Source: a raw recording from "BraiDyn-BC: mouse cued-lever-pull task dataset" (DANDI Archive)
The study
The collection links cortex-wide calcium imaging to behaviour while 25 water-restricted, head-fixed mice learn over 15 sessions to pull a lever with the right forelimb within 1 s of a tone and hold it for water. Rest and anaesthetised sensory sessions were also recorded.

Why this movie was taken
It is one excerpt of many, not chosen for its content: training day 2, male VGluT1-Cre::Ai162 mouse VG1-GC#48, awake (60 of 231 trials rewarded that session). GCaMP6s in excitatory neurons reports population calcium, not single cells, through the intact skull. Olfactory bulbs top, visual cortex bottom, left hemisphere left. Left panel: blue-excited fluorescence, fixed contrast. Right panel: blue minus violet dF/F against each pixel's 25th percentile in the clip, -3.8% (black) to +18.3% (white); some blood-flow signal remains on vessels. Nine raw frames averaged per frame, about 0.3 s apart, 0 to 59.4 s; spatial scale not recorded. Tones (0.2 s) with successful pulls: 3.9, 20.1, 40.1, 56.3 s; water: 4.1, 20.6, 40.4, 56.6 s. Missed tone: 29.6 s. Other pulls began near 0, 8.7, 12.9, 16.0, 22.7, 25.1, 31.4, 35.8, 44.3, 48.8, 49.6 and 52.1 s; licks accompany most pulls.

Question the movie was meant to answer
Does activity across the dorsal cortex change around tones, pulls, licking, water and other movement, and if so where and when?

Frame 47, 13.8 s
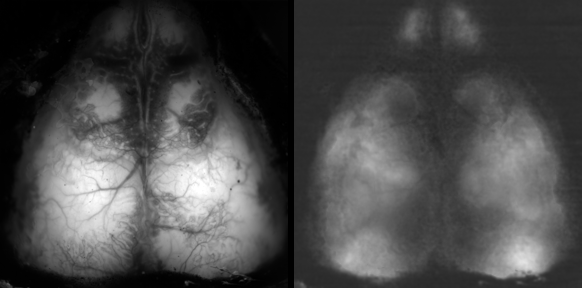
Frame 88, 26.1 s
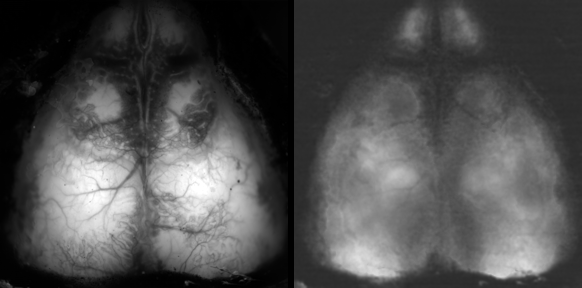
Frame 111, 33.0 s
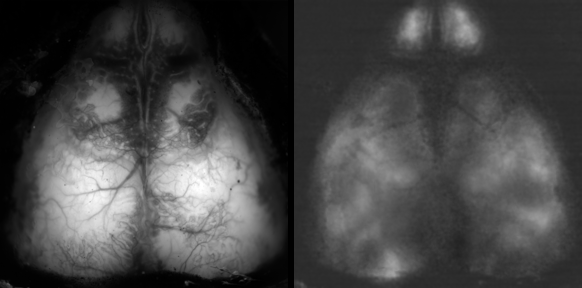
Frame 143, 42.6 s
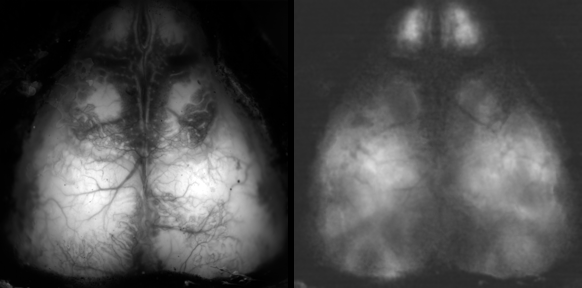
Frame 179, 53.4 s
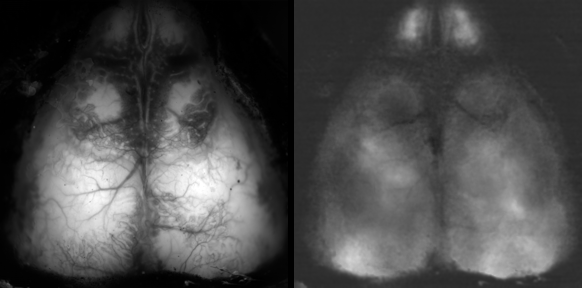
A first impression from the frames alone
Frontal cortex seems to have two compartments, a rim active with movement and an oval active at rest. At movement onset the anterolateral rim and lateral frontal strip are brightest, while the oval inside is dimmer (4.8, 13.5, 32.1 and especially 40.5 s). At 50.7 s the ovals are dark while sensorimotor cortex is active. In low-movement periods the fill changes: at 54.3 and 55.8 s the ovals themselves are raised as paired, fairly uniform patches. The notes treat frontal recruitment mostly as one area. A rest-active medial field beside a lick- or pull-active lateral field would fit known medial and anterolateral motor divisions. The rim is vessel-rich with low resting fluorescence, so blood signal could also create it.

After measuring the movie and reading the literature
Two frontal motor fields, not rest versus movement
In this mouse the outer part of frontal motor cortex brightened more than the inner part at 11 of 12 bouts of pulling and licking, and the two parts sometimes lit separately, but the inner part was also more active during movement, so it is not a rest area here.

The first reader saw a frontal rim active with movement and a medial oval active at rest. Two fields are there; the rest claim does not hold in this clip.

When the mouse pulls and licks, the whole frontal cortex brightens, but the anterolateral rim brightens more: 10.2% against 6.5% at lick onset, larger in 11 of 12 onsets. The result depends on placement: it holds at 8 or more of 12 in 11 of 15 shifted ROI sets. The fields also light separately. At 19.2 s the rim lights on both sides without the oval, with no recorded pull or lick; at 29.7 s the oval lights with midline and visual cortex, without the rim.

Blood explains little. Implied violet at onset is about 1% in the rim against a corrected signal of about 9%, and vessel pixels respond no more than the tissue between them. But violet was inferred, and it explains more of the rim than of the oval (18% v 4-6%).

The rest frames cited do not support rest. At 50.7 s the darkest patches are the rims; at 54.3-55.8 s rim and oval rise together. The oval is higher in movement (3.8%) than in quiet (1.3%), in 15 of 15 placements, and of four oval-led episodes only two fall in quiet bins. One other mouse does show the original pattern, oval higher when quiet and rim higher when moving (rec_16130679), making 1 of 5 awake movies.

Elsewhere the evidence is mixed. Two-field residual maps are visible in 5 of 5 other movies. Against posterior ROI pairs the separation is clearly unusual in 2 of 4 movies tested and borderline in 2, this one included. The rim's stronger lick response repeats in 1 of 3 testable mice.

My best explanation, at 75% for this clip, is the known division between anterolateral motor cortex and medial secondary motor cortex. Seen: the difference in response and the single-field events. Untested: area names, licking versus pulling (regressors correlate 0.96), mechanism, and whether there is a border or a gradient. Averaging and excerpting could not by themselves make a bilateral split, but scatter can distort its edge and a minute gives few events.

The nearest paper I opened, PMC7617973, already separates ALM from medial M2 by tracers and fMRI; PMC8285666 images licking fields distinct from medial ones. Left as new is only that the split is visible in this dataset. The source text I read treats MOs as one area; its Fig. 7c maps might show the ring.

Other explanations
1. Rest-active oval opposed to the rim (first reader): for - 2 of 4 oval-led episodes are quiet; oval-minus-rim is slightly positive in quiet and negative in active bins (correlation with movement -0.38, p=0.14); in one other mouse (rec_16130679) the oval is higher when quiet while the rim is higher when moving. Against - oval rises with movement in this clip in 15 of 15 placements, its residual is unrelated to movement, 4 of 5 awake movies show the oval higher in movement, and the cited 54.3-55.8 s frames light the rim too. Likelihood 0.08.
2. Blood signal in the vessel-rich rim: for - the midline sinus is haemodynamic (implied violet +9% at onset), implied violet is 0.9-1.1% in the rim v 0.5-0.6% in the oval, and free-gain violet regression explains 18% of rim variance v 4-6% of oval. Against - the rim difference signal is about 9%; vessel pixels respond no more than parenchyma (6.8 v 7.7 left, 6.6 v 6.7 right); response is unrelated to resting brightness (r=-0.06); the residual survives violet regression (r=0.90). Likelihood 0.07.
3. One graded field seen at different gain, through bone and scatter: for - shared variance is high (r 0.87-0.90), 5-7% of null pairs reach the residual r in two movies, and on the right the crossover is near the brightness edge. Against - separate events at 19.2 and 29.7 s on both sides, and the left crossover misses the edge. Likelihood 0.10.

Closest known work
PMC7617973 (opened; nearest): mouse motor cortex divides into ALM, M1, aM2 and pM2 by tracers, anaesthetised rs-fMRI, gene expression and inactivation; ALM couples to sensorimotor cortex, M2 to higher-order areas including retrosplenial. Same: lateral versus medial field and coupling pattern. Differs: no calcium movie, no lever task. Left as new: only that the split can be seen in this lever-pull dataset.
PMC8285666 (opened in passages): wide-field imaging in a licking task distinguishing ALM and tongue-jaw M1 from medial whisker M1/M2 and mPFC. Differs: whisker delay task, no oval/rim comparison in the passages read.
PMC9631115 (opened in passages): medial frontal cortex (MOs/ACA) gains visual responses with learning and also responds to movement. Differs: stimulus-driven.
PMC11116703 (opened in passages): wide-field group ICA with motor and retrosplenial components across anaesthesia and wake; no medial/anterolateral split in passages read.
PMC10255067 and PMC6859494 (abstracts only): ALM/tongue-jaw motor activity and licking.

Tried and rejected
- Regression separating licks from pulls: regressors correlate 0.96, betas meaningless.
- Direct violet test: unavailable. Violet was implied from left minus right panel (8-bit, dim pixels damped in the right panel only), unreliable at the clipped 40.5 s frame.
- Rest bins as support for the oval: failed in the main movie; held in 1 of 4 other awake movies.
- Spatial null for the residual: only borderline in main and rec_16130976.
- ROI shifts: lick result robust in 11 of 15 placements in main, 13 of 15 in rec_16130976, absent in two mice.
- Could processing make it? Bilateral mirror symmetry and the larger absolute blue dF in the rim (about 1550 v 1044-1120 raw units) argue against the percentile baseline or blue-minus-violet step alone. Nine-frame averaging (0.3 s) hides order and latency but does not create a spatial split; one-photon scatter and projection through bone can blur a border into a gradient or the reverse. A 60 s excerpt gives few single-field events and could exaggerate 19.2 and 29.7 s. Damping would lower, not raise, the dim rim.
- Default-mode literature searches returned mostly unrelated papers.

